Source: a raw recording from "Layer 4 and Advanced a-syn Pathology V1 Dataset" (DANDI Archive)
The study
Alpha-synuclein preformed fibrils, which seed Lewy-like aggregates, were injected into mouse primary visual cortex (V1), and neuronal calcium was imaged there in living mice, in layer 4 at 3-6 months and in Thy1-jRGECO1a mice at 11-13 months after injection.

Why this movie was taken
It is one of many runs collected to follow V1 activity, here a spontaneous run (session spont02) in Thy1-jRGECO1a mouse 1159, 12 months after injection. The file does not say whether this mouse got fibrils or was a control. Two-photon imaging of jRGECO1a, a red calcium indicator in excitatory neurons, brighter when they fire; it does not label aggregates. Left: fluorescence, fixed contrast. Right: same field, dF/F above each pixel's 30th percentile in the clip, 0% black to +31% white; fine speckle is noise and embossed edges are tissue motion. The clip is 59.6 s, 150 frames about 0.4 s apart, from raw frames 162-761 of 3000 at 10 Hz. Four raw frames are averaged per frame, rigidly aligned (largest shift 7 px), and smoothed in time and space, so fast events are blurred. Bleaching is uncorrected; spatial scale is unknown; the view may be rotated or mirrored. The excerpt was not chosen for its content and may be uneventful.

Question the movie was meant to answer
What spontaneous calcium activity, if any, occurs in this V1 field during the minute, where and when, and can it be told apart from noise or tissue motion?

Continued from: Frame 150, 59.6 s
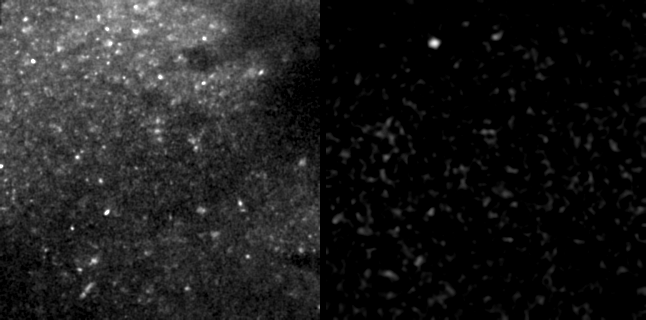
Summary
Excitatory V1 neurons convert spikes into calcium entry that brightens jRGECO1a. Somata report single cells, and the neuropil haze pools many processes. Over this minute, without a known stimulus, the field alternated between shared neuropil rises and quieter periods with isolated active cells, and many transients came from the same cells firing again.

Shared rises peaked around 3-4, 6-6.8 and 28 s, built slowly from 8.8 to about 11.6 s, and returned more weakly near 13.6-14.8, 31-34, 44-45 and 52.4 s. Recurrent or arousal-linked drive probably caused them. The three strongest came with brain movement: stable puncta dimmed by about 7%, 19% and 14%, then recovered. One ring-shaped soma fired strongly in all three (3.6-4.4, 5.2-7.2 and 27.2-28.8 s). Others fired repeatedly, in and out of shared events: one cell at 0, 3.2, 22.8 and 39.6 s, another at 12.4, 24.4, 32 and 59.6 s. The longest lull ran from about 36 to 42 s. Most activity lay in the densely labelled tissue, where signal is also easier to detect. Diffuse signal sank by about a tenth over the minute, from lower activity or bleaching.

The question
Partly answered. Spontaneous calcium activity occurs, mainly as transients of about one to two seconds in scattered dense-tissue cells. The clearest sites brighten in raw fluorescence while nearby puncta do not, and recur at the same place with the same shape, which neither noise nor sideways motion would produce.

Diffuse rises are of two kinds. Those from 8.8, 30.4 and 43.6 s occur with steady puncta, so movement and refocusing are poor explanations. Those at 3-4, 6-6.8 and 28 s coincide with movement and probably mix drive with optical change. The 13.6 s and 52.4 s rises also cover the dark zone, so light from other depths contributes. In another, motionless clip from this mouse, the diffuse signal also fluctuates by several percent with steady puncta, which supports real activity. The site at the very border at 28 s and the dark-gap spot remain unresolved; the spot beside the rod outlasts movement and may be a small active process. Because dF/F uses one baseline for a sinking signal, it flatters early activity and hides late activity. Nothing here reveals fibril effects.

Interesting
1. Cells differ in how they relate to the population. The ring-shaped soma fires strongly only with the three large shared events, whereas others are active over quiet neuropil (19.6, 39.6, 59.6 s). This resembles the range from strongly to weakly coupled cortical neurons, "choristers" to "soloists", in other work [PMC13171287]. Moderately sure, from few events. Test: correlate each soma with surrounding neuropil across all 3000 frames, excluding motion-affected ones, and compare fibril with control mice.

2. The strongest shared events coincide with brain movement, while slow dense-tissue build-ups do not. Running shifts the imaged plane in V1 and changes activity there in other work [PMC7318612], so the mouse probably moved. Moderately sure of the coincidence, less of its cause. Test: record running and pupil with a calcium-independent reference fluorophore.

3. Many of the brightest puncta show no matching dF/F transients and stay steady all minute apart from the movement bouts. They are probably lysosomal jRGECO1a, reported in V1 and in Thy1 lines [PMC4846379, PMC6181368], or lipofuscin, so baseline brightness would misrepresent the number of active cells and lower apparent dF/F. Fairly sure they are largely inactive, less sure of their identity. Test: emission spectra, unlabelled age-matched mice, and post-mortem LAMP1 staining, adding phospho-synuclein staining to check any relation to aggregates.

